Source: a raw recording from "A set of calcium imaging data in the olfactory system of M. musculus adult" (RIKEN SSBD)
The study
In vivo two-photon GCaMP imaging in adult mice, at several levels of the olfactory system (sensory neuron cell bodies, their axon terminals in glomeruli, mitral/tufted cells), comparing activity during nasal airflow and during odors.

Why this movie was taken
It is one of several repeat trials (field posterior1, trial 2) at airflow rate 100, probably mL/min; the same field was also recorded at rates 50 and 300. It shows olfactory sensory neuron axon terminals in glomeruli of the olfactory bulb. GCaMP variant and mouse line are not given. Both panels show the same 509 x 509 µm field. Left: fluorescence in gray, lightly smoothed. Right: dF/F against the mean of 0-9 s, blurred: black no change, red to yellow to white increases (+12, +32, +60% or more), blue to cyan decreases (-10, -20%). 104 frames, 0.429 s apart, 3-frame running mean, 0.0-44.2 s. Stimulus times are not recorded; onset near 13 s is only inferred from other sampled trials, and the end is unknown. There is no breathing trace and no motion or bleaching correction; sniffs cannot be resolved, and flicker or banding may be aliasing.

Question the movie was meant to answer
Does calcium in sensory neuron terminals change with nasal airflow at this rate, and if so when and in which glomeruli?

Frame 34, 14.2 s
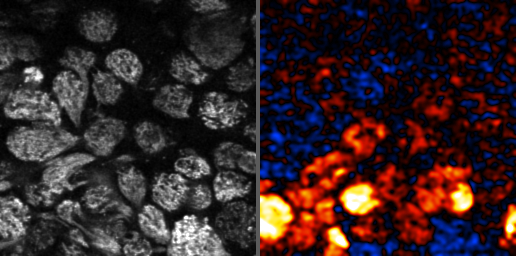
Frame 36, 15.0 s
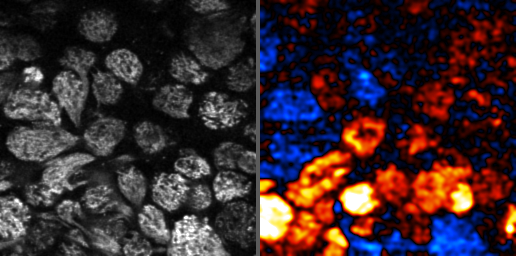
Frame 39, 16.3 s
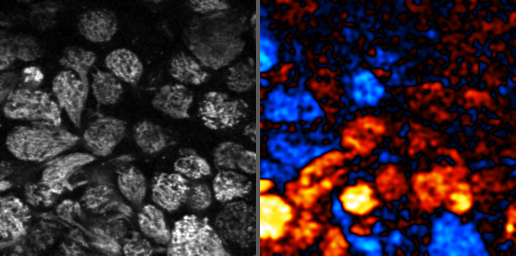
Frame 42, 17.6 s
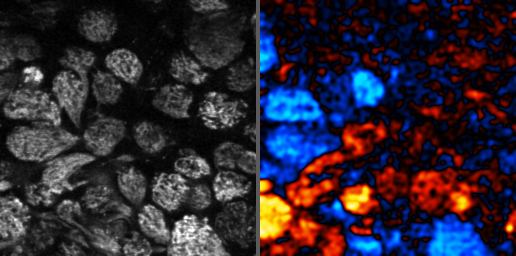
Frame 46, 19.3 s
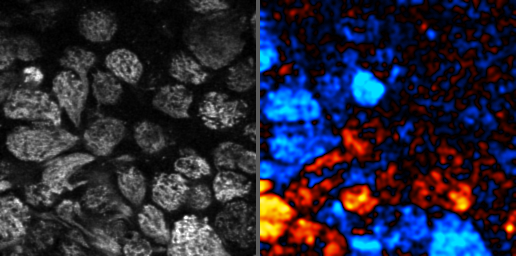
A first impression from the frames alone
Slow, deep, glomerulus-bounded calcium falls start about a second after excitation and follow their own clock. Frames show decreases hinted at by 14.2 s and clear by 15.0 s. They deepen until 19-24 s while activated glomeruli are already adapting, then reverse only after about 24 s. The dips fill glomerular outlines and reach -15 to -19%. Falls below resting calcium need either tonic input to lose or presynaptic inhibition; both are known in principle. Inference: because suppression grows while neighbouring excitation shrinks, it does not simply mirror current excitation. Loss of ambient odor or breath-driven tonic input, or slow GABA-B/D2 inhibition, would fit. The notes report the same glomeruli falling in repeat trials.

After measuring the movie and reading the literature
Airflow dims some smell-input glomeruli while exciting others
When air is blown through a mouse's nose, some clusters of smell-nerve endings brighten, while a repeatable few drop below their resting calcium level for about ten seconds and then recover; why they drop is untested.

The cause of these dips could not be tested: there is no scrubbed air, breathing trace, drug or calcium-independent channel, and every movie shows the same field of one animal.

What is seen is firm. When air flows, many sensory-neuron terminals gain calcium, and three glomeruli (blocky, small, bright bottom) lose it in 6 of 6 movies, whatever neutral reference is used; the spindle does so in 5 of 6. Depth exceeds every baseline excursion. The dips scale the glomerular texture down rather than blur it, next to neutral or excited glomeruli. Lateral motion is at most 0.25 pixels. The 3-frame mean and display mapping can alter depth or sharpness, not sign or lag.

The first reader's timing is close. Dips start 0.8-1.1 s after excitation. Simulated abrupt silencing gives only 0.1-0.4 s, so a real delay of about half a second is left. The clearest dip turns round at 23.5-24.6 s in 3 of 3 rate-100 movies and 24.9 s at rate 300, near the excited glomeruli's fall, but earlier, 21.5-23.5 s, in 2 of 2 rate-50 movies. Stimulus locking is thus suggested, not shown; recovery is generally slower in the blocky glomerulus but poorly fixed.

Two mechanisms remain. Loss of tonic drive (about 45%) fits the fall speed, the small glomerulus's similar depth at all rates, and its -23% level at rate 50 when no segment exceeds 13% excitation. Presynaptic inhibition (about 35%) fits the delay and a result against my reading: unexcited segments nearer excited ones fall more, P<0.05 in 4 of 6 movies by distance and 5 of 6 by neighbour drive. Position in the field confounds that test, and residual excitation above 5% persists in 9 and 11 segments at rate 50.

The likely source, Iwata et al. 2017, could not be opened, and the record has no text, so the authors may already show these dips. The nearest paper opened, PMC13116878, shows glomerulus-specific resting calcium partly driven by airflow, with no significant group change in clean air. Others report clean-air falls in glomerular glutamate and in output cells, and odor inhibition in sensory terminals. What is left is a repeatable airflow-associated fall in sensory terminals, in three glomeruli: a new case of a known kind.

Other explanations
1. Presynaptic inhibition (GABA-B or D2) driven by excited neighbours, about 35%, raised after check. For: residual delay, deeper falls near excited glomeruli, depth of blocky and bright at rate 300. Against: small is not graded with rate; small and blocky dips outlast most excitation at rate 50; PMC7335155 cites evidence that GABA-B reduction is largely intraglomerular. The spatial correlation is confounded with position in the field, and segments are not independent.

2. Changed natural breathing under forced flow: part of the tonic class, no trace.

3. Axial focus shift, about 5%. Against: preserved texture, sharp boundaries, opposite signs side by side. No z-stack; small correlated lateral motion of 0.1-0.2 px occurs.

4. Hemodynamic absorption or pH, about 10%. Slow time course and nearness to active glomeruli fit; whole-glomerulus selectivity fits poorly. No reference channel.

5. Bleaching or drift, about 2%: real in 100_1 and 50_3, cannot make a fall with recovery locked to stimulus.

6. Display processing, about 3%: the 3-frame mean blurs excited and falling signals alike, so it cannot reverse sign or make the lag; baseline choice and neutral reference do not remove the three dips. Gamma, offset and 8-bit rendering can change depth only.

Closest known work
Nearest opened: PMC13116878 (passages). Resting glomerular calcium in awake mice is glomerulus-specific, falls with nostril plugging and TTX, and depends slightly on ambient odor. Same: tonic, airflow-linked input that could be lost. Differs: Twitch-2B not restricted to OSNs, steady state; clean air at 300 mL/min gave no significant group change, though some glomeruli rose or fell slightly, which weakens a pure washout account. Left as new: repeatable falls in OSN terminals during imposed airflow.

PMC8059884 (passages): inhalation sometimes lowers glomerular glutamate signal, attributed to clean air. Differs: glutamate sensor on mitral/tufted dendrites, phasic.

PMC6597857 (passages): clean-air inhalation suppresses calcium in some mitral/tufted cells. Differs in cell type.

PMC7335155 (passages): OSN terminals; inhibitory responses more easily detected in glomeruli than in OSN bodies. Same compartment and sign; odors, not airflow. It cites Inagaki et al. 2020 on widespread inhibition, not found.

PMC5676773 (not opened; abstract): odor inhibition of Drosophila OSNs through constitutive receptor activity.

PMC7444323: tried, unavailable.

PMC4585128 (passages): habituation; no sub-baseline falls in those passages.

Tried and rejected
- My earlier statement that suppressed glomeruli are not simply those nearest excited ones: withdrawn; the test came out the other way.
- 'Excitation is gone at rate 50': narrowed; maximum 10-13% left, 9 and 11 segments above 5%.
- All of the slow onset as indicator clearance: rejected; simulated lag 0.1-0.4 s against 0.8-1.1 s.
- One turning time for all movies: rejected at rate 50.
- Depth set by excitation strength across trials: not for small; 100_1 has ordinary excitation (123%) but the shallowest dips.
- Brighter glomeruli always fall more: only moderate (r -0.30 to -0.58, 51 segments).
- Baseline covariance as evidence of tonic activity: clearer only in 100_1 (0.90 against 0.41), which drifts.
- Spindle and left-edge areas share the time course: no, at rates 50 and 100 their fitted turns mostly sit at the 18 s bound.

